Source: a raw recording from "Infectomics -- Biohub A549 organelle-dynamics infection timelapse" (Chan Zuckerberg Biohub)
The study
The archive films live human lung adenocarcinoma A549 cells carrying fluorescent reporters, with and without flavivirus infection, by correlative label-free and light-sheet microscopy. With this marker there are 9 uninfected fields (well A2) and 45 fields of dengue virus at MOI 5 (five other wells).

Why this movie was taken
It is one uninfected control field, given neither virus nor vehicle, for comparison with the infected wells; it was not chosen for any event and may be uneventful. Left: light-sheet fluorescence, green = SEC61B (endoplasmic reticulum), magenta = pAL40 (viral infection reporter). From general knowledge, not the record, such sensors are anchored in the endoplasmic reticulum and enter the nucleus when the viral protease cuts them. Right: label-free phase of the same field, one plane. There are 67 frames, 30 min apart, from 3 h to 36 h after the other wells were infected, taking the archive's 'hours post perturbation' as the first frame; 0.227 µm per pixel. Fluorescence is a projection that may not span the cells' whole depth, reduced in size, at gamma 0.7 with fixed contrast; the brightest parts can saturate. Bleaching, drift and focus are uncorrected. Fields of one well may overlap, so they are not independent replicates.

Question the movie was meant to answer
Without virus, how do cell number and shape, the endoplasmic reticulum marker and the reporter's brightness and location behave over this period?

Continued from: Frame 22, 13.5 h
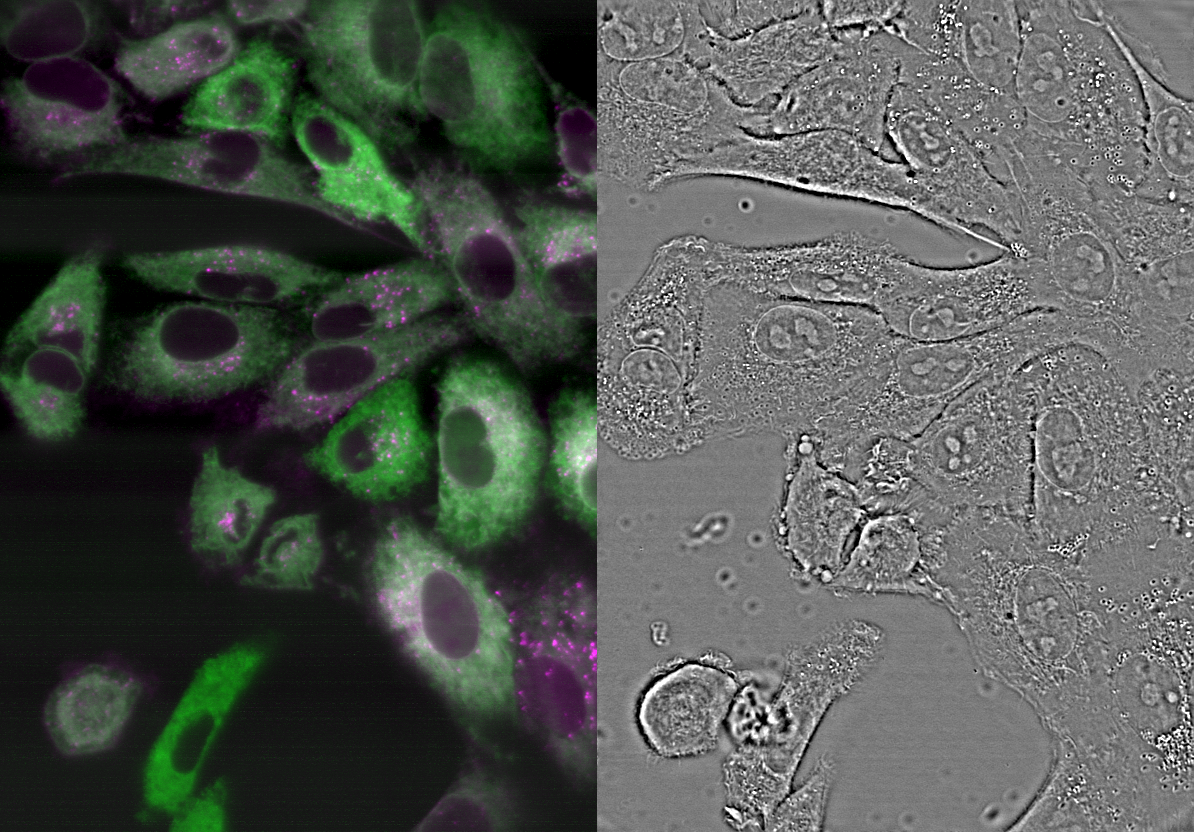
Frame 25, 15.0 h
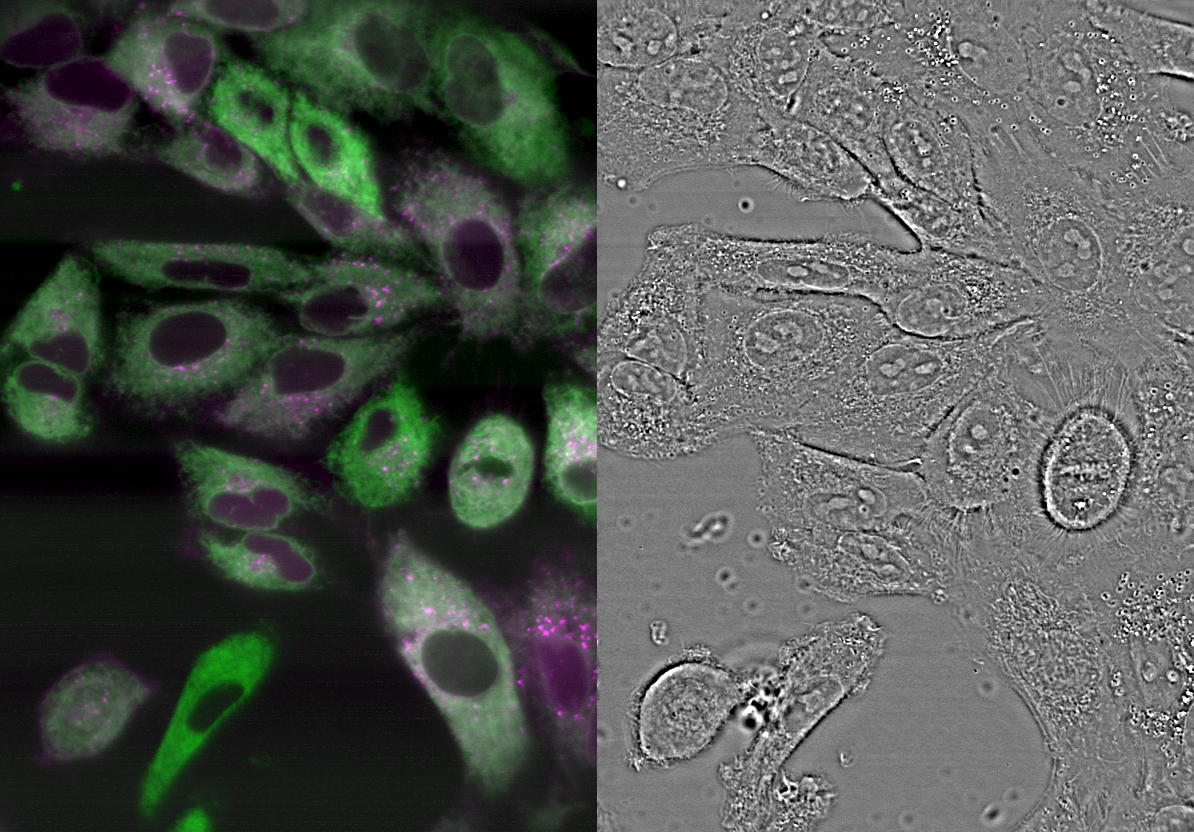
Two more cells commit to mitosis. The stretched cell at the upper island's free edge still has a nucleus at 13.5 h, is rounded at 14.0 h, and by 14.5 h is two cells narrowly joined, each with ER around a re-formed nucleus. By 15.0 h both daughters have flattened against the island, so nuclear breakdown through cytokinesis took an hour or less. Its indented nucleus, which I put down to crowding, did not stop division.

The large SEC61B-bright cell is flat with an intact nucleus at 14.5 h but rounded by 15.0 h, anchored by retraction fibres. A granular bar crosses its short axis, coinciding with a gap in SEC61B: very likely a metaphase plate excluding ER, with division yet to come.

The 13.5 h daughters have rebuilt their nuclei, still lobed, and spread. The large round cell flattens slightly, while the cell below the metaphase cell elongates along the open substrate. The reporter remains punctate, without a sustained nuclear shift.

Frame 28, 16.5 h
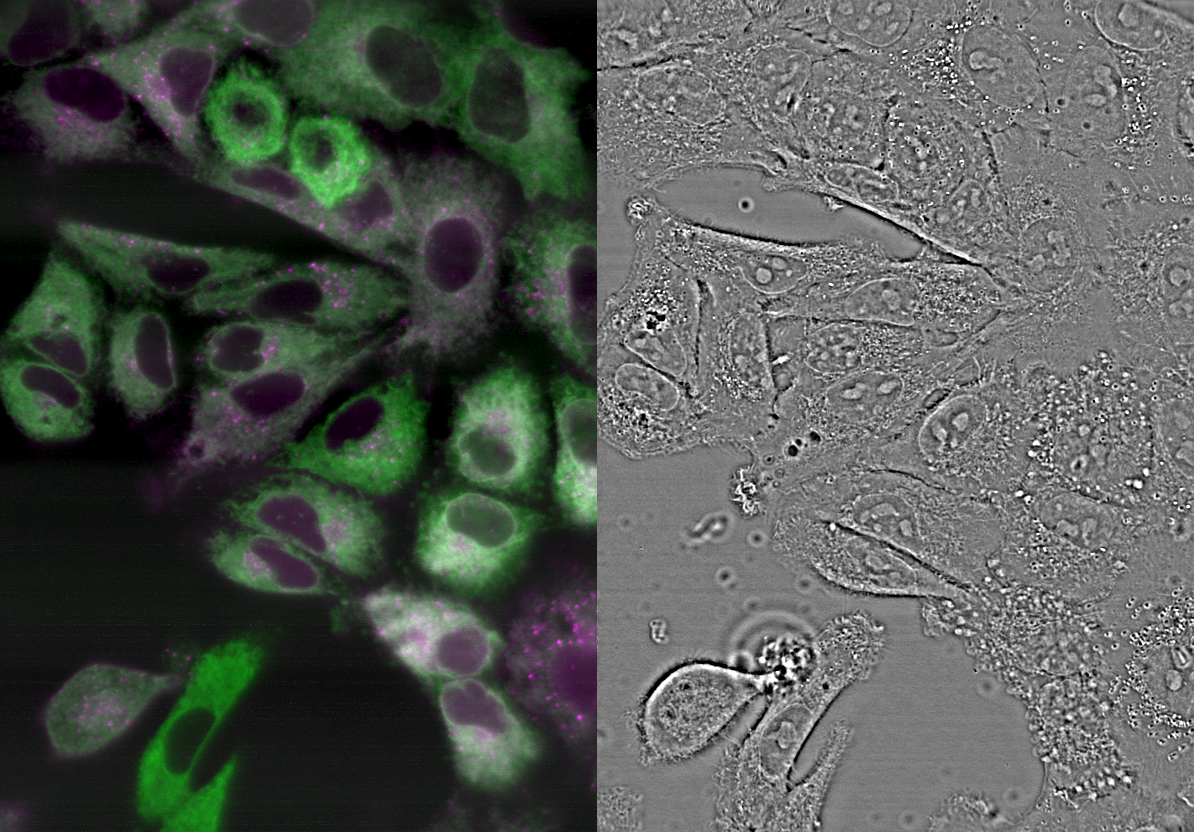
Three divisions complete within this interval. The metaphase cell is two daughters by 15.5 h, confirming the plate. Their small nuclei, one seen as two separate lobes, become single, larger and rounder by 16.5 h as the ER rebuilds their envelopes.

The large cell below it still has an ER-rimmed oval nucleus at 15.0 h, but its nucleoli are gone and its diffuse nuclear reporter is about 40% weaker than at 14.5 h, with no such drop in SEC61B there. The envelope has probably begun to leak: nuclear pore disassembly makes it permeable during breakdown (PMC10355831). At 15.5 h the cell is a blebbing hourglass whose SEC61B gaps mark a chromatin bar in each half and probably the spindle midzone between, so loss of the ER rim through anaphase took under half an hour. By 16.0 h both nuclei have re-formed and their diffuse reporter is back near the mother's level at 14.5 h. A weak nuclear pool, presumably soluble, is thus lost and regained through mitosis without virus.

A middle-island cell retracts and loses its nuclear outline by 15.5 h, becomes two by 16.0 h, and has flattened daughters by 16.5 h.

The upper SEC61B-bright sisters draw in but keep their nuclei, so this is not yet mitosis. The large round cell becomes teardrop-shaped, finally polarizing.

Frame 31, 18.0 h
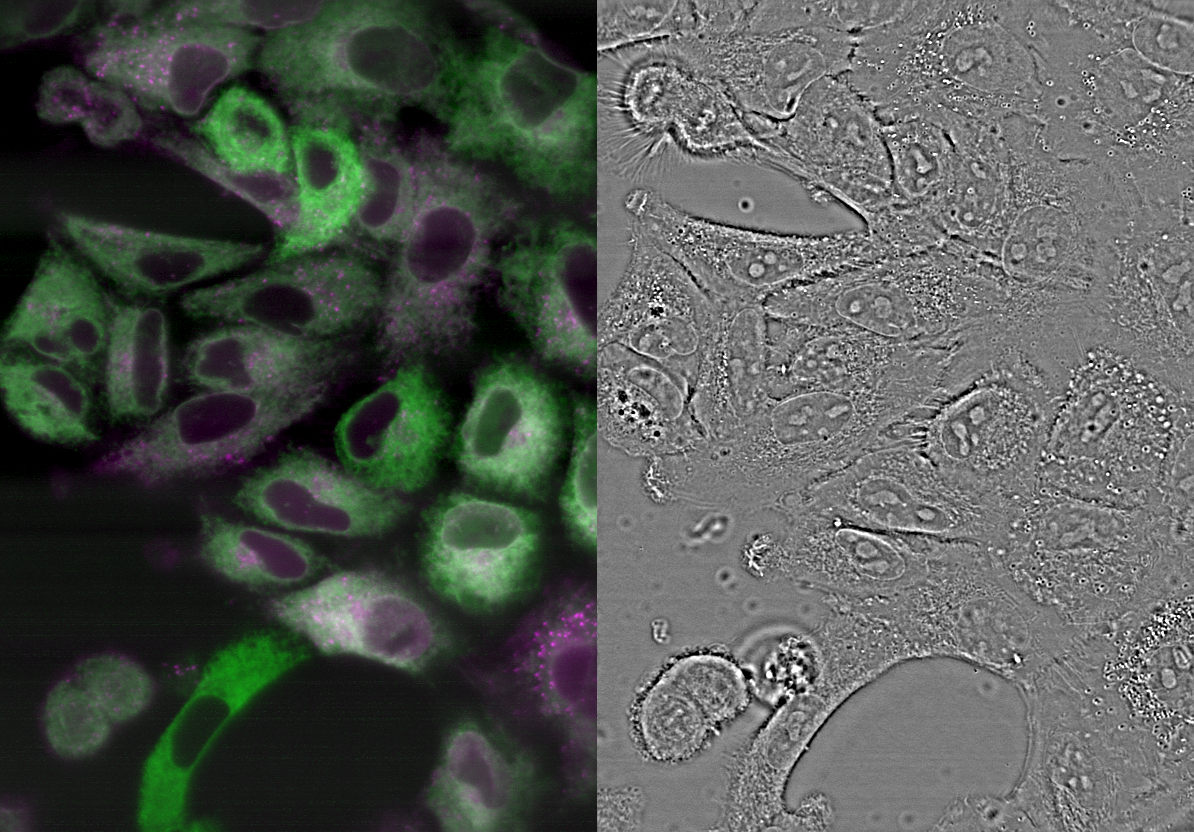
The culture keeps proliferating, and the large round cell turns out to be viable. Its teardrop shape was at most brief polarization: it is spherical by 17.0 h and two apposed cells by 17.5 h, so I was wrong to suspect poor viability. Both products carry reporter puncta but remain round at 18.0 h, so re-spreading is slower than in earlier pairs, probably because the mother was poorly attached.

At the edge above the gap, a flat cell still has a nucleus at 17.5 h, but by 18.0 h it is an hourglass ringed by retraction fibres, passing from breakdown to cytokinesis within about half an hour.

The daughters with diffuse nuclear reporter move apart and keep that signal, so it outlasts mitotic exit without virus. The SEC61B-bright elongated cell extends to meet the upper daughter, bridging open substrate; the taut, curved edge suggests contractile tension. The upper SEC61B-bright sisters re-spread with nuclei intact, so their retraction was not mitotic.

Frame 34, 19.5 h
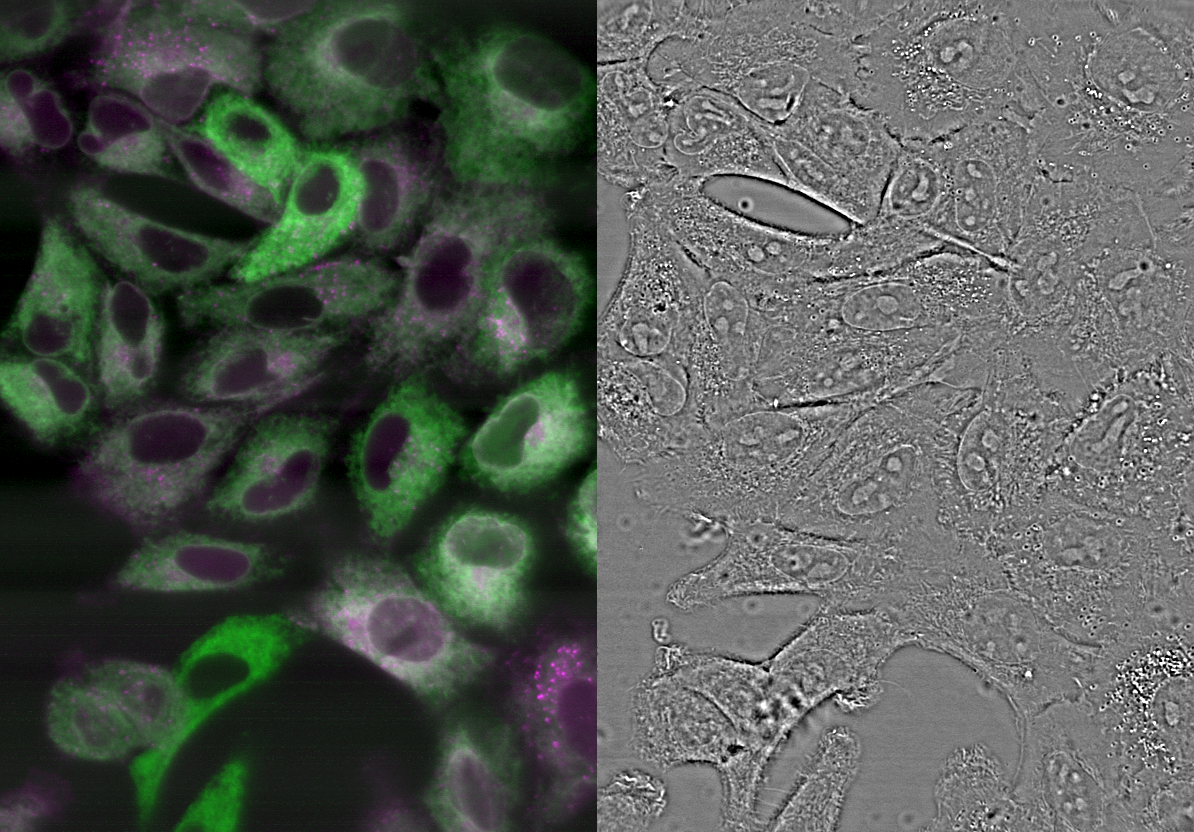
The culture spends this interval re-spreading, with no new division visible. The hourglass cell at the upper edge is two flat daughters with re-formed nuclei by 18.5 h. Their nuclei are still folded or lobed at 19.5 h, probably because envelope reassembly outpaced nuclear rounding. As they spread, they and the cells opposite close the mouth of the gap, reducing it to a lens-shaped hole.

The poorly attached pair also recovers. It touches the SEC61B-bright elongated cell by 18.5 h and flattens by 19.5 h with nuclei outlined by ER, about two hours after division, confirming viability and slower re-adhesion. The small refractile cell between them is reduced to dark granules, suggesting fragmentation or uptake by neighbours; neither is shown.

In the middle island, two neighbours separate. One swings its bent nucleus around with its reporter cluster on the concave side, while the other elongates and its indented nucleus becomes oval, so indentation is reversible. Diffuse nuclear reporter persists in the two daughters without a marked increase.

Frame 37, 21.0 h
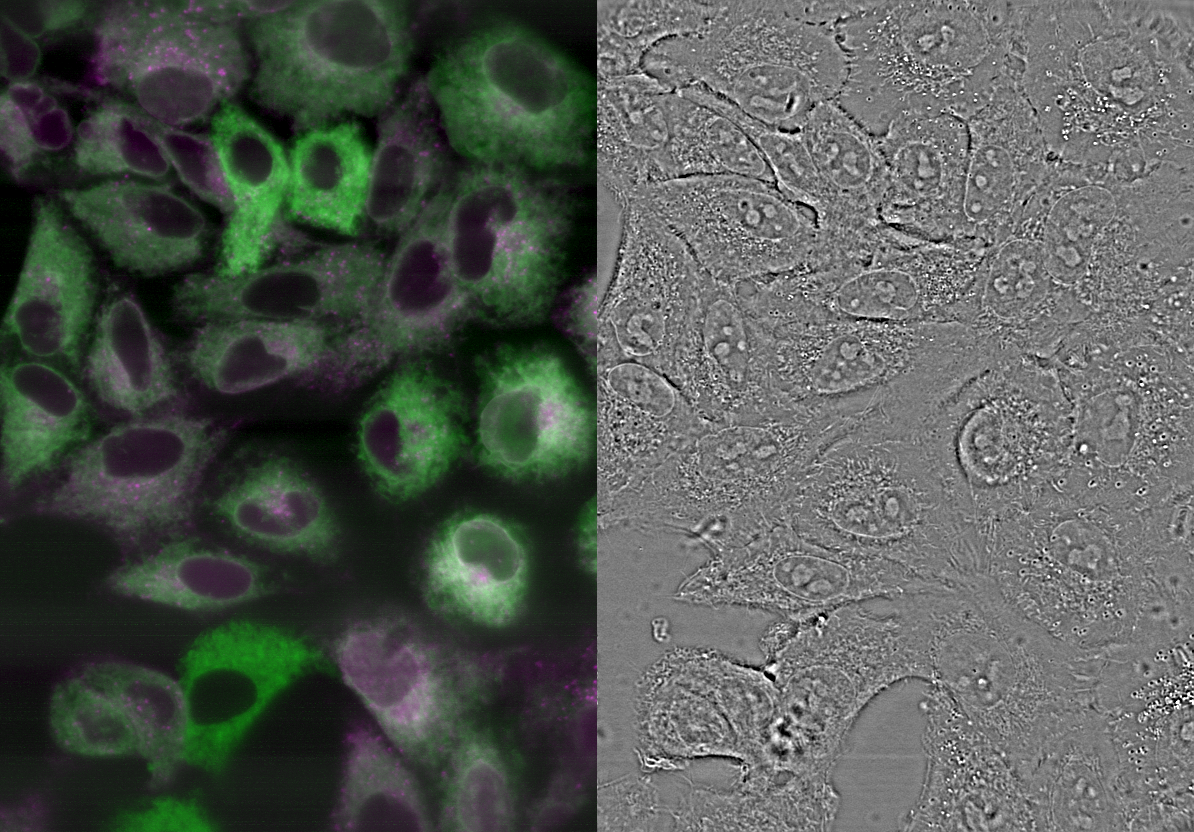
The culture is closing gaps rather than dividing. The elongated cell below the lens-shaped hole broadens by 20.0 h and closes it by 20.5 h, probably by advancing a lamella, although tension along the rim could help. Lower down, the SEC61B-bright bridging cell withdraws its long process and broadens, while another cell enters from below, so the open substrate shrinks to a narrow wedge.

Nuclei are also being repositioned. In one spread cell the reporter cluster travels from one side of the nucleus, around its end, to the other between 19.5 and 21.0 h, and the nucleus's concave face keeps pointing at it, as if nucleus and cluster turn together against the neighbouring cell. In the middle island another nucleus bends sharply around its cluster. These clusters probably sit near the centrosome, where dynein gathers vesicles and microtubule or actomyosin forces can deform the nucleus.

A neighbouring SEC61B-bright cell draws in its tail and rounds by 21.0 h, but keeps its nuclear outline, so mitosis is not shown. Diffuse nuclear reporter persists in the earlier daughters without a marked increase.

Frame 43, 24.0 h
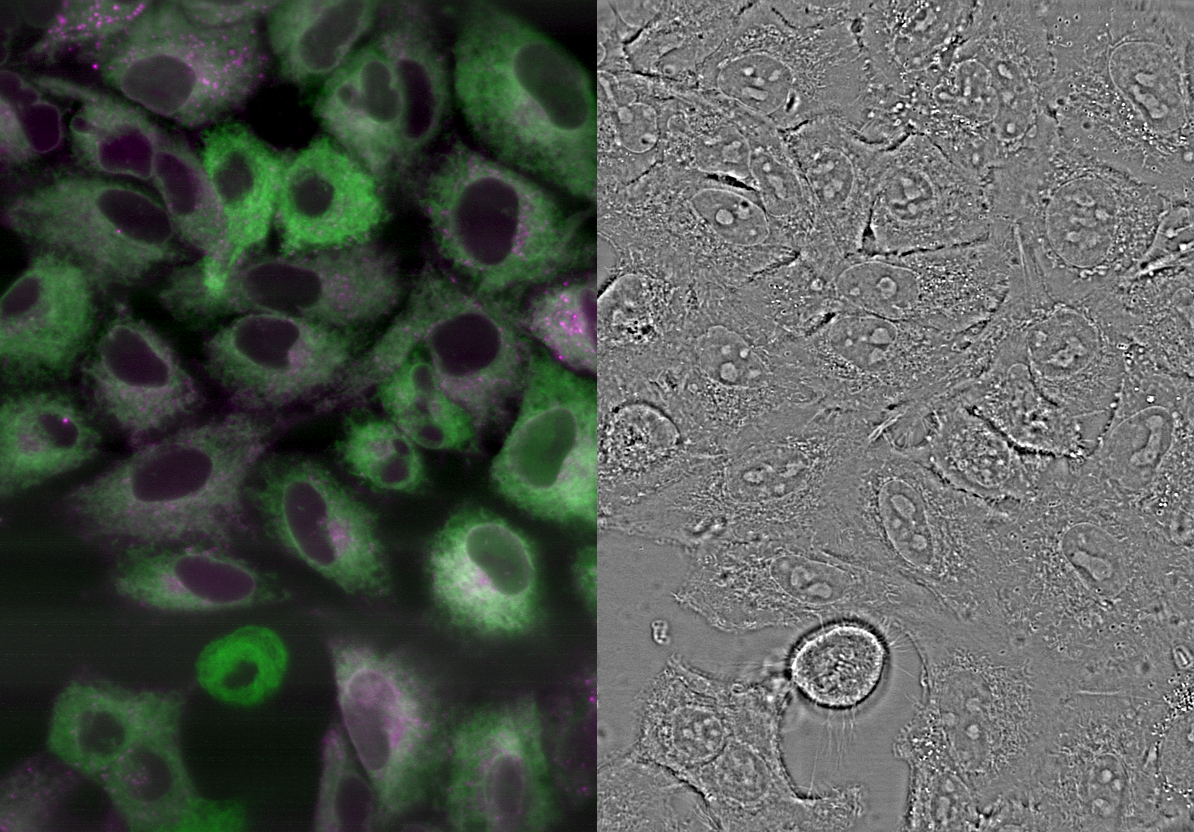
The culture swings back to dividing. The SEC61B-bright cell whose mitosis I left open at 21.0 h was preparing to divide: its nuclear outline shrinks, then is lost by 22.5 h as ER fills the space. It is two cells by 23.5 h, and by 24.0 h both have lobed, ER-bounded nuclei, slower than the half-hour breakdown-to-cytokinesis seen earlier. A cell at the top of the field contracts by 23.0 h and is probably two flattening daughters by 24.0 h, one with a lobed nucleus. A round cell at the lower edge probably divides at 22.5–23.0 h, partly out of view.

The SEC61B-bright bridging cell is spread with an intact nucleus at 23.5 h, but by 24.0 h it is round on retraction fibres. A small gap in its ER probably holds condensed chromosomes, so it has likely entered mitosis, reopening substrate it had covered.

The sharply bent nucleus becomes a broad oval, so this deformation is reversible too. Reporter remains punctate, with the faint diffuse nuclear signal persisting in the same daughters.

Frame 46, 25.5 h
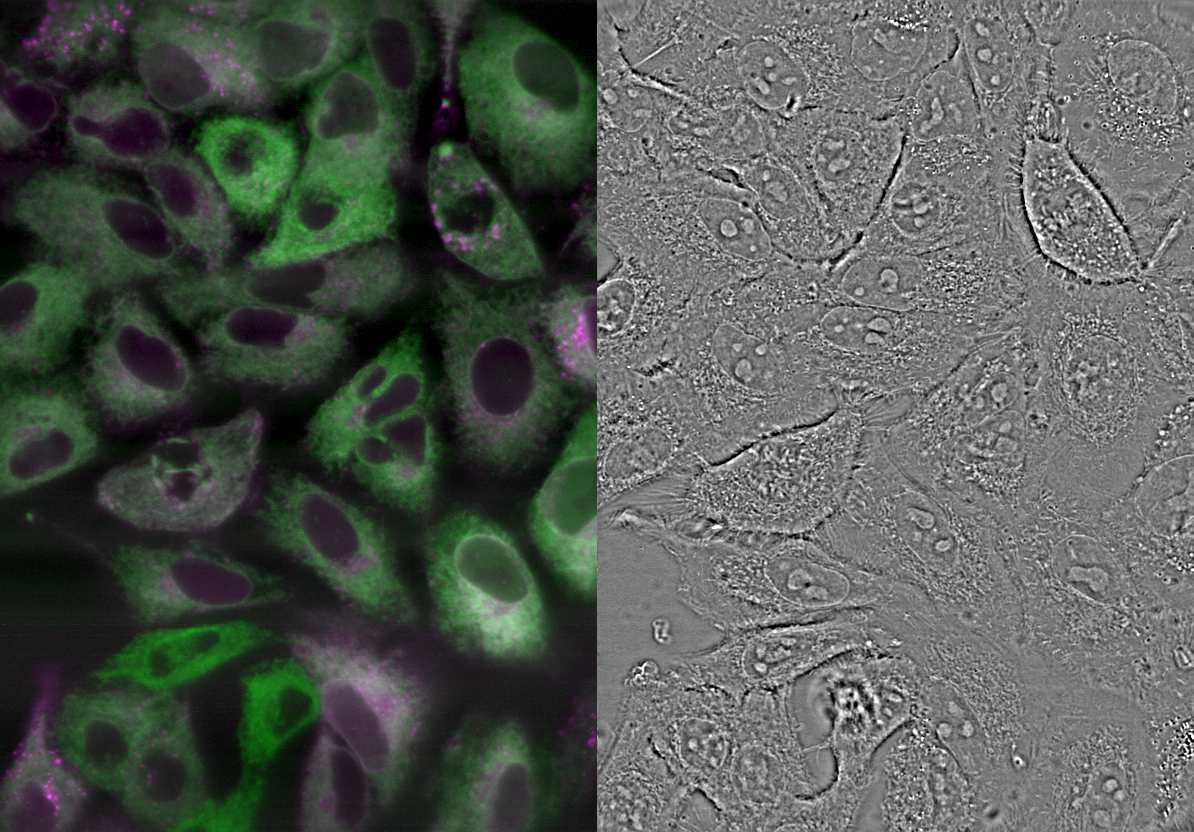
The culture keeps proliferating. The SEC61B-bright bridging cell was in mitosis: by 24.5 h it is two daughters with ER around small re-formed nuclei, and by 25.5 h they are spread and their nuclei are larger, refilling part of the substrate it had exposed.

Two more cells probably enter mitosis together. A spread cell above that gap and one at the upper edge of the field both have smooth nuclei at 25.0 h, but by 25.5 h they have contracted and lost that outline. ER membranes cut into ragged central gaps, fitting recent envelope breakdown around condensing chromosomes. In the upper cell, reporter puncta previously gathered mainly beside the nucleus are scattered around the gap, probably as interphase microtubules reorganize.

The slow-dividing pair flattens, but each daughter's nucleus remains split into lobes or separate compartments. Incomplete nuclear rounding or chromosome missegregation could explain this. Diffuse nuclear reporter persists without a marked increase.

